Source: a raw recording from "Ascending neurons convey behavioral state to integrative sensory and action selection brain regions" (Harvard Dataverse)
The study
The authors screen ascending neurons, which project from the fly's ventral nerve cord to the brain. They image the axons by two-photon microscopy while a tethered adult female Drosophila behaves on a ball, and ask how their activity relates to behavior.

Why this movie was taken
It represents one line of the screen; different lines label different neurons and are not controls for each other. SS45363 split-Gal4 drives OpGCaMP6f (cyan, calcium) and tdTomato (red, activity-independent); whitish means both are bright. Top: side camera, fly facing right, scale unknown. Bottom: synchronized cross-section of axons in the neck connective, about 0.13 µm/pixel horizontally, vertical scale unknown. White outlines and magenta numbers are burned-in axon ROI marks and can hide part of an axon. The excerpt lasts 9.97 s at 30 frames/s, but the two-photon image updates only about 4.3 times/s. CO2 is puffed from a needle in front of the fly at 4.6-6.2 s and 8.4-10.0 s (±0.2 s). The rendering is noisy and compressed, not dF/F, so activity may be invisible; black or warped margins are probably padding or motion correction. The fastest leg steps are barely resolved.

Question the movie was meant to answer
Does fluorescence in these axons change with the fly's behavior or with the puffs, and if so when and in which ROIs?

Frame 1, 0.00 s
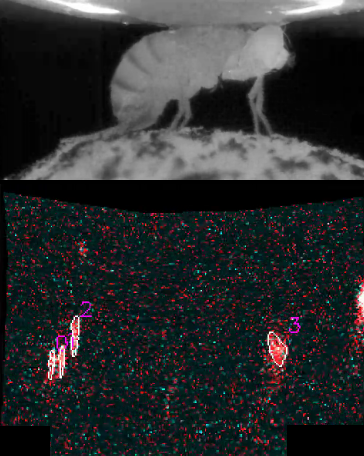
Ascending neurons carry information about the body from the ventral nerve cord to the brain. Their cell bodies lie in the cord, and their axons climb through the neck connective, which is cut here in optical cross-section, so each axon appears as a small spot. Leg and body circuits, proprioceptors and descending commands can all drive such cells. When one spikes, calcium enters the axon and OpGCaMP6f should brighten relative to tdTomato, which marks the axon regardless of activity and helps reveal movement of the tissue. The experiment asks whether SS45363 axons signal the fly's own actions, the later CO2 puffs, or both.

The front and middle legs rest on the ball, the abdomen curves down toward the surface, and a hind leg is stretched straight back behind it, which is not an ordinary resting stance. A single frame cannot tell what movement this belongs to. No puff is due for more than 4 s, so this is a pre-stimulus reference. Three narrow ROIs (0, 2 and one whose number is obscured, presumably 1) cluster on one side of the connective, with ROI 3 on the other. TdTomato dominates ROI 3 and calcium signal is modest, consistent with low activity, although this rendering cannot establish silence. An unnumbered structure at the lateral edge beyond ROI 3 is bright in both channels; its identity is uncertain.

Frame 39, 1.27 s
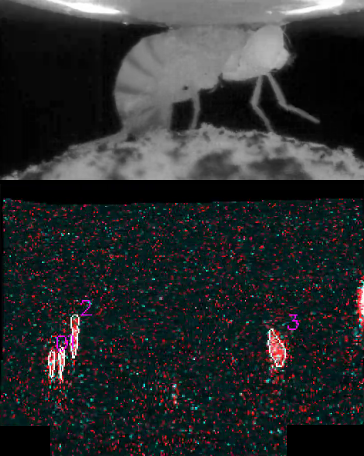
The fly is moving its legs vigorously but not travelling: it rocks the ball to and fro beneath mostly planted feet. The ball's pattern runs toward the head at 0.10-0.23 s, reverses, and changes direction about seven times by 1.27 s, ending close to where it began. Both hind legs are stretched back behind the abdomen for the first 0.3 s, and a hind leg flicks back again at about 0.87 and 1.23 s. A front leg is lifted and replaced at intervals. Legs braced in front while the hind legs work around a down-curved abdomen suggest posterior grooming, although a side view cannot show the legs touching each other or the abdomen. Leg motor circuits in the nerve cord presumably drive this rhythm, with leg proprioceptors reporting each movement.

The axons show no calcium rise that stands out from image-to-image noise: ROI 3 stays dominated by tdTomato, and the signal around ROIs 0 and presumed 1 keeps a steady balance. The backward pushes within this rocking therefore bring no visible response. The connective also shifts, carrying the bright lateral structure out of view and back, so its disappearance is not silencing.

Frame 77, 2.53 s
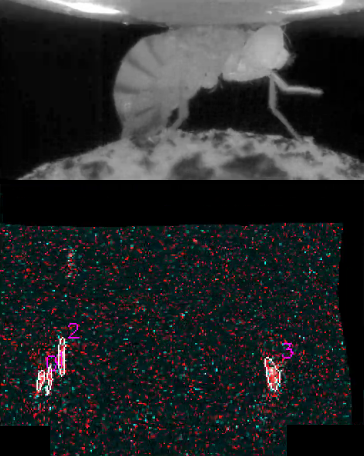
The fly keeps rocking the ball rather than walking, with a short slackening around 1.45-1.55 s. The front feet stay planted from about 1.7 to 2.23 s and are carried back and forth with the surface, so their steady pose is not a pause. A hind leg is stretched back behind the abdomen at about 2.13-2.33 s and the middle legs work close under it, which again fits posterior grooming better than stepping. A front leg lifts at 2.27 s, and from then to 2.53 s the ball's pattern runs steadily toward the head, one of the largest backward pushes so far.

That push is a useful test, because it has no puff with it. Neither ROI 3 nor ROIs 0 and presumed 1 gain OpGCaMP6f relative to tdTomato beyond image-to-image noise, so pushing the ball backward does not by itself raise calcium visibly. A brief or weak signal could still be missed with four or five images per second. The connective shifts strongly at 2.53 s, and ROI 3's smaller profile then probably reflects that displacement rather than a change in activity.

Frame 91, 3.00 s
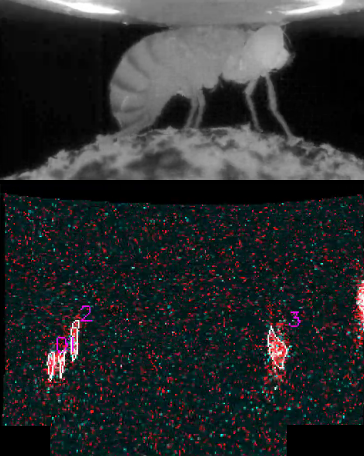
The fly shifts from rocking the ball toward forward stepping. Two tailward runs of the ball's pattern, at about 2.57-2.77 s and 2.90-3.00 s, are separated by only a slight reversal, so for once the movement adds up to forward travel. A hind leg is stretched behind the abdomen at 2.77 s and drawn in by 2.83 s, a front leg reaches forward at 2.93-2.97 s and lands by 3.00 s, and the middle legs come forward from beneath the abdomen. The leg circuits are probably leaving the hind-leg action for coordinated propulsion.

ROI 3 shows no OpGCaMP6f rise clearly separable from tdTomato, and ROIs 0 and presumed 1 keep their earlier balance. ROI 3's profile is larger than at 2.53 s, but the connective has moved back and the bright lateral structure has partly re-entered view, which supports the earlier reading that displacement changed its size. Only two new two-photon images span this interval, too few to resolve single steps, so a slow or weak walking signal is still possible.

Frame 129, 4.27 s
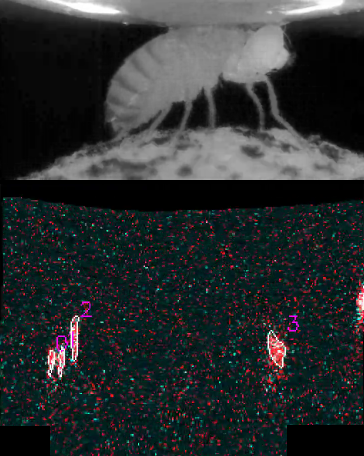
The fly now walks forward in earnest, its longest run so far. After a small backward slip at 3.03-3.10 s the ball's pattern runs tailward from about 3.17 to 3.67 s, reverses briefly at 3.73-3.83 s, and then runs tailward faster than before to the end of the interval. A front leg is thrust forward at 3.43 s as a hind leg trails far back, and front legs swing again at 3.70-3.77, 3.90-3.97 and 4.10-4.20 s with landings between; by 4.27 s they are down. The abdomen has lifted clear of the hind legs, so the leg circuits are driving propulsion.

This is a better test of a sustained walking signal than the earlier rocking, because calcium from repeated spiking should have time to accumulate. ROI 3 still stays tdTomato-dominated with no progressive OpGCaMP6f rise, and ROIs 0 and presumed 1 also stay within their earlier range through the image shown at 4.17 s. That weakens the case for a strong walking signal in these axons. The lateral structure narrows and returns as the connective shifts. No puff is due until about 4.6 s, so the CO2 will probably reach a walking fly, and any response must be separated from changes in gait.

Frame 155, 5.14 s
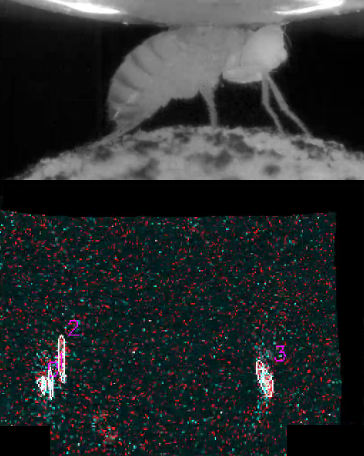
The fly abruptly reverses and the SS45363 axons raise their calcium, both around the due time of the first puff. Forward walking slows by about 4.5 s, and from 4.53 to 4.97 s the ball's pattern runs toward the head as fast as it had run tailward, so the fly is walking backward rather than making one kick. A hind leg appears stretched far behind the abdomen at 4.67, 4.83, 5.00 and 5.10 s, each time for a single video frame, which fits rapid, repeated rearward swings. The ball then slips slightly tailward and the legs settle by 5.14 s.

ROIs 0 and presumed 1 may begin to gain OpGCaMP6f in the image shown at 4.40 s and clearly do so at 4.64 s. ROI 3 gains clearly at 4.64 s and is strongest at 5.10 s, but only along its inner side; its outer side stays tdTomato-dominated. ROI 2 is unclear. The connective shifts only by 5.10 s, after the rise, so displacement alone is unlikely.

The clear rise is displayed about 0.1 s after the reversal begins, which is shorter than one two-photon image, so the order cannot be settled. The earlier ball-rocking included backward pushes without a rise, so CO2 sensing, arousal or a walking-backward command fit better than backward motion of the ball alone.

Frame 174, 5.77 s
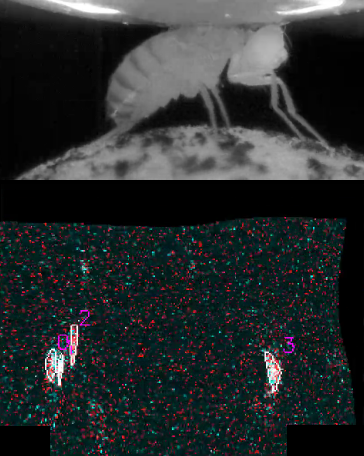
The calcium signal outlasts the retreat that came with it. ROI 3 still shows OpGCaMP6f mixed with tdTomato along its inner side in the two new two-photon images, and ROIs 0 and presumed 1 stay bright in both channels, although the connective shifts between images. ROI 2 looks mostly tdTomato, so it may not share the response.

The fly makes one last short backward push at 5.20-5.23 s, with a front leg lifted and a hind leg swinging rearward at 5.27 s. The front legs then stay planted in line until about 5.63 s and the ball barely turns, while the middle legs adjust. From 5.67 to 5.77 s the ball slips a little tailward and a hind leg swings back once more, at 5.70 s, perhaps a correction of stance rather than a return to walking.

Persistence through this near-pause argues against calcium simply following each step. Continued spiking during the ongoing puff, sustained arousal or postural signaling, or slow indicator decay could each explain it.

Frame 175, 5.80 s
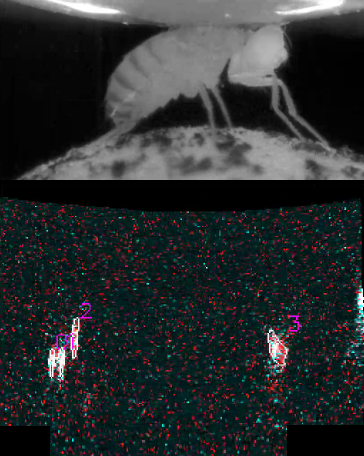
The fly holds its posture over this single video frame: all visible legs and the ball's pattern are nearly unchanged, so this adds no support for a return to forward propulsion.

A new two-photon image shows that calcium remains raised in at least some of the axons late in the first puff. ROIs 0 and presumed 1 are still bright in both channels, though less so than at 5.34 s, so clearance may be starting there. ROI 3 keeps OpGCaMP6f along its inner side, while its outer side is dominated by tdTomato. The same division has been present since the response began, and it has survived several shifts of the connective, so two neighbouring processes with different activity are likelier than a changed cross-section. The connective has shifted again, bringing the bright lateral structure back into view. ROI 2 looks paler than before, but its outline covers too much of it to claim a response.

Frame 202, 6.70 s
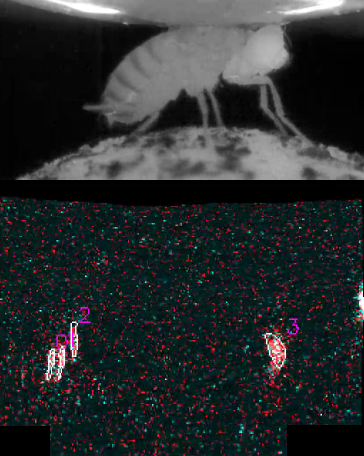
The SS45363 axons clear their calcium gradually while the fly is almost motionless, and the decline begins before the puff is due to end. ROIs 0 and presumed 1 and the inner side of ROI 3 are weaker at 6.04 and 6.27 s than at 5.3-5.6 s, and by the image first seen at 6.50 s ROI 3 is back to its pre-puff balance, with ROIs 0 and presumed 1 nearly so. ROI 3's inner side stays richer in OpGCaMP6f than its outer side until 6.27 s and loses the difference only as calcium falls, which is what one active process beside an inactive one would give. ROI 2 remains unclear.

Apart from a small front-leg adjustment by 6.10 s, the legs and ball hold nearly steady to 6.60 s, so the axons do not simply encode this posture. Adaptation during the puff, puff offset and slow indicator decay after the retreat all fit.

By 6.64 s a front leg lifts, and by 6.70 s the ball's pattern is running tailward, the abdomen straightens, and a thin process, probably a lifted hind leg, projects behind. The two-photon image on screen was first shown at 6.50 s, so any accompanying calcium change is not yet visible.

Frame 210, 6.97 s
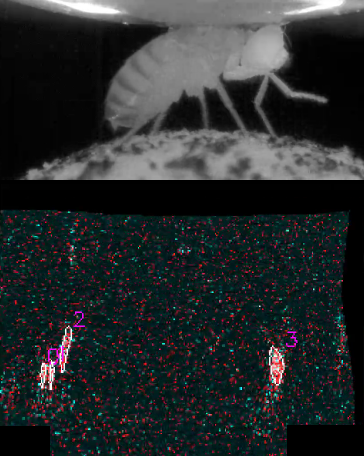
The leg circuits have restarted forward walking, about half a second after the puff was due to end, and the SS45363 axons show no clear calcium rise with it. A front leg reaches forward by 6.80 s, is down by 6.87 s, and one is raised again at 6.94-6.97 s. A middle leg swings forward at 6.94 s and lands by 6.97 s. The ball's pattern runs steadily tailward, so these are propulsive steps. The process behind the abdomen is gone by 6.74 s, which fits a brief hind-leg swing at the start of the bout.

In both new two-photon images ROI 3 remains dominated by tdTomato, and ROIs 0 and presumed 1 do not regain their puff-period brightness, while ROI 2 is still unclear. This weakens forward stepping as the cause of the earlier rise, leaving the puff, the backward step or associated arousal as candidates. The connective shifts as walking starts, and about 0.3 s is too short to exclude a slow increase.

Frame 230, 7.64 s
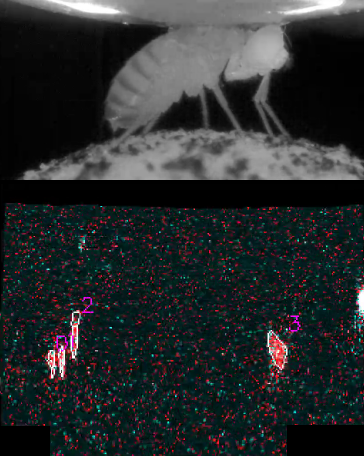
The fly stops its brief forward bout and settles into near-stillness, while the SS45363 axons stay at low apparent calcium. The raised front leg is down and the ball has stopped by about 7.00 s; after that only small leg adjustments remain, with one slight slip of the ball near 7.4 s. The leg circuits have probably switched from propulsion to holding posture.

Two new two-photon images show no delayed OpGCaMP6f rise after that bout: ROI 3 remains dominated by tdTomato on both its sides, and ROIs 0 and presumed 1 do not regain their puff-period brightness. ROI 2 also shows mostly tdTomato. This further weakens forward walking as a strong driver, although the bout lasted only about 0.3 s. The fly was similarly still late in the first puff, when ROI 3 was brighter in OpGCaMP6f, so stillness alone does not explain that signal. CO2, the retreat and arousal remain unseparated.

The connective moves back as walking stops, returning the bright lateral structure to view, and provides a fairly stable, quiet reference before the second puff.

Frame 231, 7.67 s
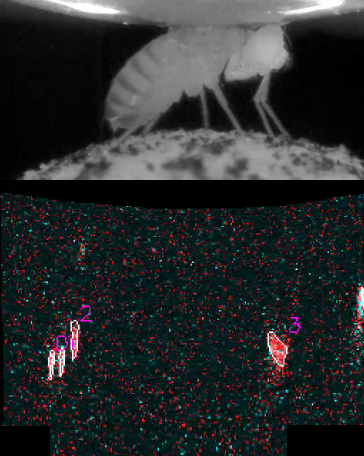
The fly holds its standing posture, with no visible leg or ball movement over this single video frame, and the SS45363 axons remain at low apparent calcium. In the new two-photon image, tdTomato still dominates ROI 3, with only a faint pale streak no larger than earlier image-to-image noise. ROIs 0 and presumed 1 stay well below their puff-period brightness, and ROI 2 is mostly tdTomato.

This extends the quiet baseline to about 1.5 s after the first puff was due to end, so any rise near 8.4 s should be easier to recognize.

The lateral structure is narrower and the ROI outlines have changed slightly although the legs are still. The connective therefore probably moves without stepping too, perhaps from gut or neck movement, and the baseline is less stable than the last note implied. A small intensity change alone should not count as a response.

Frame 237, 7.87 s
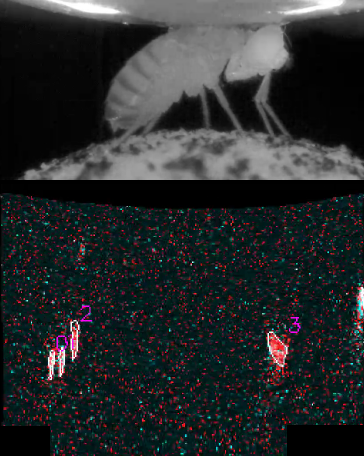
The fly keeps holding its stance: the legs stay planted and the ball's pattern does not shift detectably. The leg circuits have now kept propulsion off for nearly 0.9 s, since the forward bout ended at about 7.00 s. Holding still like this probably needs steady motor output and proprioceptive feedback from the loaded legs, although neither is visible here.

No new two-photon image arrives in this interval. The unchanged ROIs are the 7.67 s image held on screen, so they cannot show that SS45363 calcium stayed low, and they do not test whether the connective has settled. What the interval adds is behavioral: with about half a second left before the second puff is due, the fly is standing, whereas before the first puff it was walking. If the axons brighten next time before any leg moves, CO2 sensing or arousal would gain weight over retreat as the cause.

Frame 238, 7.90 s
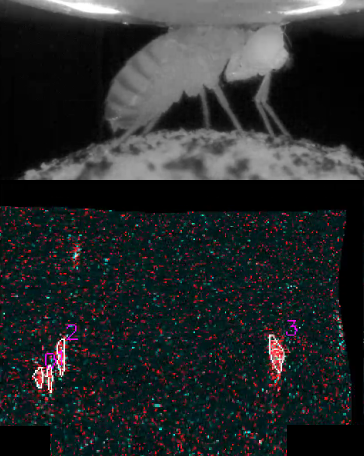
The SS45363 axons remain at low apparent calcium while the fly holds its stance, with the second puff about half a second away. A new two-photon image ends the gap noted at 7.87 s: tdTomato still dominates ROI 3, and the leftmost narrow axon, now less hidden by its outline, is also filled mostly with tdTomato. ROI 2 and presumed ROI 1 show no clear OpGCaMP6f gain.

The connective has shifted sharply since the previous image, carrying most of the bright lateral structure out of view and narrowing ROI 3, yet the legs and ball have not moved. This strengthens the view that the tissue moves without stepping, perhaps through neck muscles, gut movement or a postural change the side camera cannot resolve. Because ROI 3 keeps its tdTomato-dominated balance despite this shift, displacement alone becomes a less likely explanation for its OpGCaMP6f gain during the first puff.

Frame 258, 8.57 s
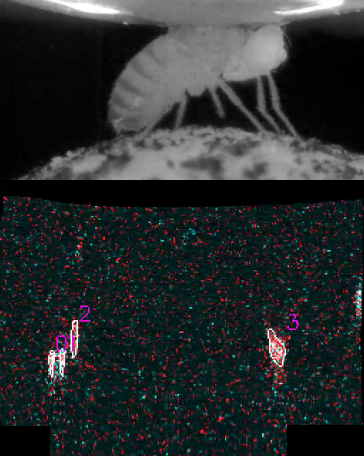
The SS45363 axons probably raise their calcium again around the due time of the second puff, and the first sign comes while the fly is still. In the image first shown at 8.37 s OpGCaMP6f fills much of ROIs 0 and presumed 1 and extends just beyond their outlines. ROI 3 shows at most a hint, no greater than in the quiet image at 8.14 s, and ROI 2 still looks mostly tdTomato. Earlier shifts of the connective during rest brought no such gain in ROIs 0 and presumed 1.

The legs and ball stay still through 8.47 s. At 8.50-8.54 s the ball's pattern moves toward the head, planted feet are carried forward relative to the body and a front leg lifts; by 8.57 s a middle leg is up and the backward push has already ended. This retreat is only about a tenth as long as the first.

If each two-photon image is shown when or after it is acquired, the gain in ROIs 0 and presumed 1 cannot be feedback from that stepping. CO2 sensing, arousal or a signal preparing the retreat remain possible; in other work, descending neurons for backward walking fire before the backward step [PMC6197219]. The image appears within the uncertainty of puff onset, so timing cannot separate these.

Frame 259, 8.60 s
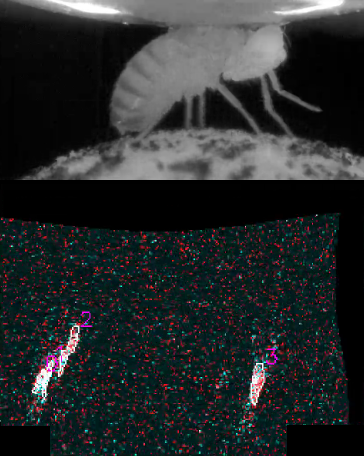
The fly's retreat is already over: the ball's pattern has turned tailward at about 8.57 s and moves faster tailward in this frame, so the leg circuits have switched to forward propulsion within about 0.1 s. The middle leg that was lifted at 8.57 s is set down further back beside the other, and a front leg leaves the ball stretched ahead, as in a forward swing.

In the new two-photon image calcium in the SS45363 axons is clearly raised. ROIs 0 and presumed 1 are strongly bright in both channels, and ROI 3 now joins them, with OpGCaMP6f along its inner side and tdTomato dominating its outer side. The same division accompanied the whole first response, which strengthens the idea of two neighbouring processes, only one of them active. ROI 2 looks paler, but its outline prevents a firm reading. The connective has tilted and shifted sharply, so the size of the gain since the image at 8.37 s is uncertain. CO2 and the recent retreat overlap here, so neither can be singled out.

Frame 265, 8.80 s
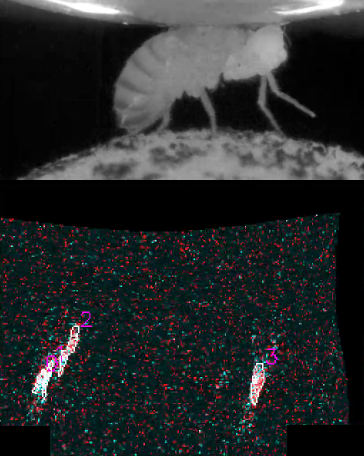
The fly has turned its retreat into forward walking. The ball's pattern runs tailward throughout the interval, while a planted leg ahead of the middle pair is carried back with it at first. Front legs are raised ahead of the head at 8.60, 8.70 and 8.80 s, with landings between, so the leg circuits are probably producing rapid forward steps, although the left and right legs cannot be followed reliably. Both retreats may be short avoidance responses, but this one lasted less than 0.1 s and gives way to walking while CO2 is still due, whereas the first was a run of backward steps followed by near-stillness.

No new two-photon image arrives, so SS45363 calcium during this switch is unknown. The next images can test whether the signal persists during forward walking, which earlier evoked no clear rise; slow indicator decay would complicate a brief persistence.

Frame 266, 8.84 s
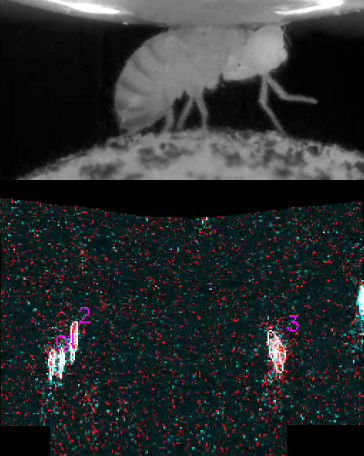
The SS45363 axons keep their calcium raised as the fly walks forward during the second puff, and ROIs 0 and presumed 1 are at least as rich in OpGCaMP6f as at any earlier point. In the new two-photon image their signal extends past their outlines, and OpGCaMP6f still mixes with tdTomato through the inner and middle part of ROI 3. ROI 2 is paler than in any earlier image, but spread from its bright neighbours and its outline make a response there uncertain. The connective has swung back, tilting the profiles the other way and returning the lateral structure to view. ROI 3's outer edge remains richer in tdTomato despite the new tilt, which favours a real difference within the ROI.

The raised front leg lifts further and straightens, while a middle leg has moved tailward, consistent with continued forward stepping.

Forward bouts without CO2 gave no clear rise, so sustained CO2 input or arousal fits well. Only about 0.3 s has passed since the brief retreat, however, so slow indicator decay could also explain the persistence.

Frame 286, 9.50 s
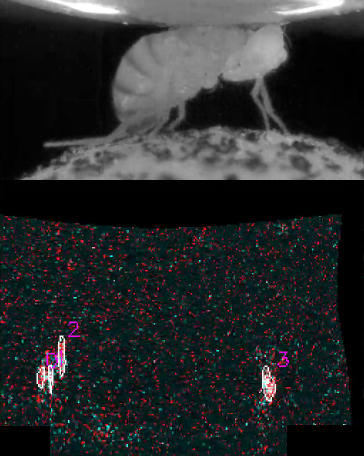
The fly stops travelling forward and returns to rocking the ball, while calcium starts to fall in some SS45363 axons. The forward run ends at about 8.90 s. The ball's pattern then moves toward the head at 8.94-9.04 s, tailward at 9.07-9.20 s, slightly headward, and tailward again at 9.34-9.44 s, leaving only a slow forward drift. Front-leg swings land by 8.94, 9.24 and 9.50 s. The abdomen curves down again, a hind leg lies stretched back at about 9.0-9.1 s, and from 9.40 s one is held straight behind, off the ball. This resembles the opening of the movie and is probably posterior grooming rather than walking or a kick.

Two new two-photon images show ROIs 0 and presumed 1 clearly less rich in OpGCaMP6f than at 8.84 s, although the puff is still due; part of the change at 9.31 s could come from a marked shift of the connective. ROI 3 keeps OpGCaMP6f along its inner side with little loss. ROI 2 remains unclear.

The early fall in ROIs 0 and presumed 1 fits adaptation or decay from a response tied to puff onset. ROI 3's persistence well after the retreat makes a signal for backward pushing alone less likely, though continuing CO2 input, arousal or slow decay remain possible.

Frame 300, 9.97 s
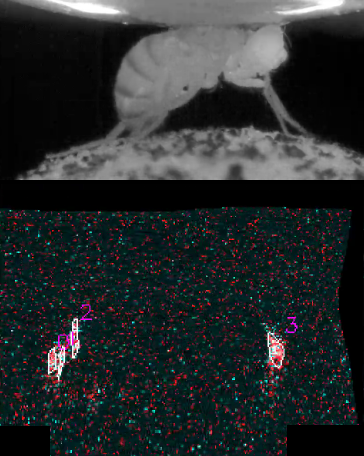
Calcium in the SS45363 axons continues to fall before the second puff is due to end, while the fly keeps moving its legs. In the two new two-photon images tdTomato regains ground in ROIs 0 and presumed 1 and in ROI 3, where a pale mixture remains, so the axons have not fully returned to their quiet state. ROI 2 still shows no dependable gain. Adaptation or decay after a response near puff onset explains this more easily than puff offset, and the connective shifts again.

The fly still rocks the ball instead of travelling: the pattern moves toward the head at 9.54-9.64 s, tailward to 9.80 s, and slightly headward again by 9.97 s. A front leg swings at 9.57 s and again at about 9.9 s, landing each time. The hind leg stays stretched behind to about 9.74 s and is drawn in by 9.77 s, far too long for a walking swing, so a held grooming posture is likely.

Across the movie, ROIs 0, presumed 1 and the inner side of ROI 3 rise with both puffs but not clearly with forward walking, standing or the rocking before the first puff. Two trials cannot separate CO2 from arousal or a retreat command.

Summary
Ascending neurons carry body-related signals from the ventral nerve cord to the brain, and spiking in their axons should raise OpGCaMP6f relative to tdTomato. For the first 3 s the fly mostly rocked the ball to and fro with its hind legs working behind a down-curved abdomen, probably posterior grooming, and then walked forward from about 3.2 to 4.5 s. The axons stayed tdTomato-dominated through this, apart from a possible first gain in ROIs 0 and presumed 1 at 4.40 s. Around the first puff the fly walked backward from 4.53 to 4.97 s, and ROIs 0, presumed 1 and the inner side of ROI 3 clearly gained calcium by 4.64 s. The signal outlasted the retreat while the fly was nearly still, weakened from about 5.8 s and was close to baseline by 6.5 s. A forward bout at about 6.7-7.0 s and standing until 8.47 s brought no clear rise before the second puff was due. ROIs 0 and presumed 1 then brightened in the image shown at 8.37 s, before a very short backward push at 8.50-8.54 s, and ROI 3 followed by 8.61 s. The fly walked forward to about 8.90 s and then returned to rocking. ROIs 0 and presumed 1 fell from 9.07 s and ROI 3 by about 9.5 s, with the puff still due. The leg circuits thus changed action during both puffs.

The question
The movie answers partly. OpGCaMP6f rises relative to tdTomato with both puffs in ROIs 0, presumed 1 and 3: compare 0.00 s with 5.14 s, and 7.64 s with 8.84 s. ROI 2 shows no dependable response. Forward walking at 3.2-4.2 s and 6.7-7.0 s, and standing at 7.0-8.3 s, brought no clear rise. Backward pushes during the early rocking brought none either, and one at 2.27-2.53 s was larger than the retreat in the second puff, so backward motion of the ball is not enough. Both puffs came with a retreat, so CO2, airflow, arousal and a retreat command stay confounded. Two puffs, puff times known only to 0.2 s, slow imaging, connective movement and the lack of dF/F prevent a firm answer.

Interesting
1. ROIs 0 and presumed 1 gained calcium in the image shown at 8.37 s, while the legs were still, and the retreat began at 8.50 s. At the first puff a weaker gain appeared at 4.40 s, just before the reversal at 4.53 s, with the clear rise after it began. The axons may report the stimulus or a retreat command rather than feedback from stepping. Confidence is moderate for the order at the second puff, low at the first, and low for the cause. Puffing air versus CO2, with exact valve and scan times, and comparing trials with and without retreat would test this; silencing the neurons would test whether retreat needs them.

2. ROI 3's inner side gained OpGCaMP6f in both puffs while its outer side hardly changed, and ROI 2 seemed not to join ROIs 0 and 1. The line may label active and inactive axons side by side. Confidence is moderate for ROI 3, where the division survived several tissue shifts, and low for ROI 2, which its outline hides. Single-cell labelling and motion-corrected ratios would help.

3. The connective moved sharply between 7.64 and 7.90 s while the legs stayed still. Neck muscles could be pulling on it; the gut is less likely if it was removed, as in a published preparation for imaging these axons [PMC6197219]. The movement is fairly certain, its source unknown. Imaging the neck alongside the connective would test this.

